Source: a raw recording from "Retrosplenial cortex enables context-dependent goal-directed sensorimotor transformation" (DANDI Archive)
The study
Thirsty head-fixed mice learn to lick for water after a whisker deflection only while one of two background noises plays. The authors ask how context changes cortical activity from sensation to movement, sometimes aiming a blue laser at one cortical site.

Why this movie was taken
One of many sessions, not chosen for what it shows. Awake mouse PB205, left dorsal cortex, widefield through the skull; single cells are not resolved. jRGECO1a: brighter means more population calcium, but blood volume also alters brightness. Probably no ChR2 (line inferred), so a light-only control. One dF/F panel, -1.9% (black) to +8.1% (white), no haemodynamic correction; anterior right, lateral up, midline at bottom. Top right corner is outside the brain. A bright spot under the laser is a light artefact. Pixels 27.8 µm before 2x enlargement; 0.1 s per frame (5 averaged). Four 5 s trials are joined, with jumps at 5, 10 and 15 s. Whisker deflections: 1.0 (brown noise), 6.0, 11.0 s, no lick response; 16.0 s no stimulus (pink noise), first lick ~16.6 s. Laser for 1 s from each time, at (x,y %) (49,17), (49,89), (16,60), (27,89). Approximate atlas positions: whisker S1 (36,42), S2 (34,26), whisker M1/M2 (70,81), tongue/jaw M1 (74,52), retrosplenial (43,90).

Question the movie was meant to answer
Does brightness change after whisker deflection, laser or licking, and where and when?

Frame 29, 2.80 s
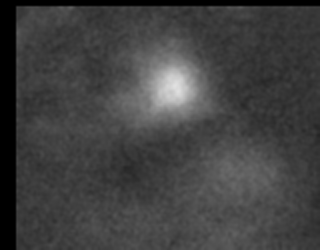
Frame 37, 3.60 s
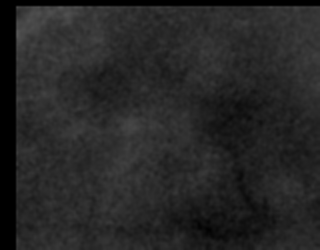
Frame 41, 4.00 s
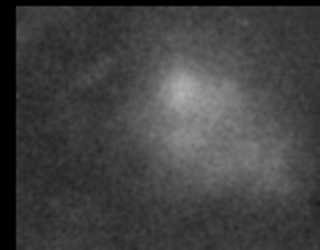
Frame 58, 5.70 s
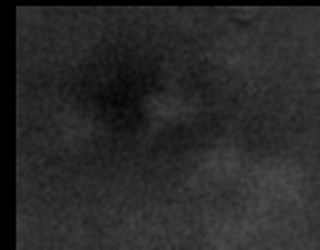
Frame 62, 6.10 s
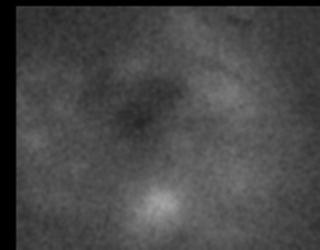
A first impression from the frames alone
Two neighbouring sensorimotor networks often alternate as positive and negative images of each other. Seen: when the compact focus (plus frontal patch) is bright, the anterolateral strip is often the darkest tissue (3.4, 6.6 to 6.8, 15.9 s). When the strip is bright, the focus is often a dark hole (6.1, 11.1, 11.9, 17.6 s). At 13.0 s the strip is bright without a distinct focus. The notes treat most of these as separate pauses. Exceptions with both active occur at 4.0, 5.1 and 12.5 s. Inference: the two could be competing body-part or movement representations (for example snout or paw against jaw or tongue), with suppression between them. Leftover dimming after a burst could mimic part of this, but not the strip going dark during a burst.

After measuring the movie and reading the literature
Two face-movement areas do not truly alternate
A few frames show one sensorimotor area bright while its neighbour is dim, but the two areas brightened and dimmed together in every trial of this movie and of five others, so alternation is not supported and only a weak hidden suppression remains possible.

First, what could not be tested: movement video, haemodynamic correction and the other trials of these sessions were unavailable, so cause and body part are untested.

The first reader saw two neighbouring sensorimotor patterns trade places: a compact focus anterior to the whisker area, and an oblique strip through tongue/jaw cortex. Some named frames do look that way: 6.1, 11.9 and 17.6 s (strip high, focus lowish) and 3.4 s (the reverse). Others do not: the strip is not bright at 11.1 s, only slightly below median at 6.6-6.7 s, and when truly dark at 6.8 s the focus has collapsed too.

Over time the regions do not alternate. Without global-mean removal they correlate positively (+0.36), in 4 of 4 trials and 11 of 12 short windows. Opposed frames are rarer than a shuffled null predicts (5 against 12.5; 7 against 15), while both-low frames are commoner (34 against 19). Added suppression of about 0.2 of focus amplitude would have turned r negative; weaker suppression is not excluded.

Some results lean the other way. In this clip the strip is lower at 9 of 13 focus peaks (mean -0.19 +/- 0.12%); its level does not rise from focus-mid to focus-high frames; and across the 6-7.4 s burst train levels are uncorrelated (-0.06), though changes correlate at 0.70. In one PB206 movie opposed frames are at chance.

The other movies do not rescue the idea. Raw r is positive in 5 of 5 and in 20 of 20 trials, and the strip is higher at 26 of 35 focus peaks in the four calcium ones. Whole-brain-mean removal gives -0.23 here, but also -0.23 in tdTomato; a reference outside both regions gives +0.28. The reader's refutation condition is met within these clips.

Processing: a constant baseline subtraction cannot change r, and averaging five raw frames should not invent slow alternation (inference). Joined trials were centred separately, and dropping the first frames changes nothing. Four 5 s trials are a small excerpt, and choosing stills could produce the impression. Projection through the skull mixes light, and tdTomato is also positive, so shared scatter, blood or motion may inflate the positive r and hide a weak effect.

What remains is ordinary: a focus coupled more to a frontal patch than to the strip in 3 of 5 calcium movies. The source keeps only positive links. The nearest known effect is cue-evoked suppression of orofacial cortex (PMC8285666), and nothing here adds to it.

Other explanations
1. Mutual suppression between body-part representations: about 4%. For: frames 3.4, 6.1, 11.9, 17.6 s; strip lower at 9 of 13 focus peaks in main. Against: strip higher at 26 of 35 focus peaks in the four other calcium movies (6/8, 3/8, 10/12, 7/7); raw r positive in all trials.
2. Global-mean removal: explains the negative partial r. It is -0.23 in main and also -0.23 in tdTomato, but +0.61 in the same mouse's other session; with a reference outside both regions main is +0.28.
3. Blood volume or after-burst dimming: plausible for the focus hole at about 10.6-11.4 s, where the focus sits at the display floor. Cannot be separated without a haemodynamic channel.
4. Weak suppression (below about 0.2 of focus amplitude) hidden by shared scatter, blood or motion: not excluded. tdTomato also shows positive r (+0.53), so the positive correlation itself is not proof of shared neural activity.

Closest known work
Nearest, PMC8285666 (opened by passages), Esmaeili et al. 2021. Same: widefield mouse cortex; orofacial sensorimotor cortex (tjS1/tjM1) goes down while adjacent secondary motor cortex goes up. Differs: trial-averaged, whisker-evoked, in hit trials of trained mice, backed by spikes; not a spontaneous seesaw with a focus in front of the whisker area. Left as new here: nothing, since the seesaw is not supported.
PMC5328594 (opened by passages): spontaneous mesoscale motifs and seed-pixel maps with mouth, nose, forelimb and barrel regions, global fluctuations subtracted first; I found no claim of this pair alternating.
PMC13313688 (opened by passages): same dataset; positive links only.
PMC4923135 (not opened; abstract): human fMRI; global signal regression may introduce spurious negative correlations.

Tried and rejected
Whole-brain-mean partial correlation: negative in main but equally in tdTomato. Lagged correlation: minimum -0.07 in main; -0.26 in one PB206 movie and -0.25 in tdTomato at lags of 1.2 s. Search for anticorrelated pixels in the strip: minimum per-trial r -0.13 in main, medians 0.24 to 0.58. Short windows for brief alternating epochs: 0 of 12 below -0.3 in main. Focus position moved to the data-driven peak: no change in main; in tdTomato the peak lands on the non-brain-like anterior edge, so its value (0.98) is ignored. Side-tissue subtraction: main +0.31, lowest -0.03 in rec_16214443.

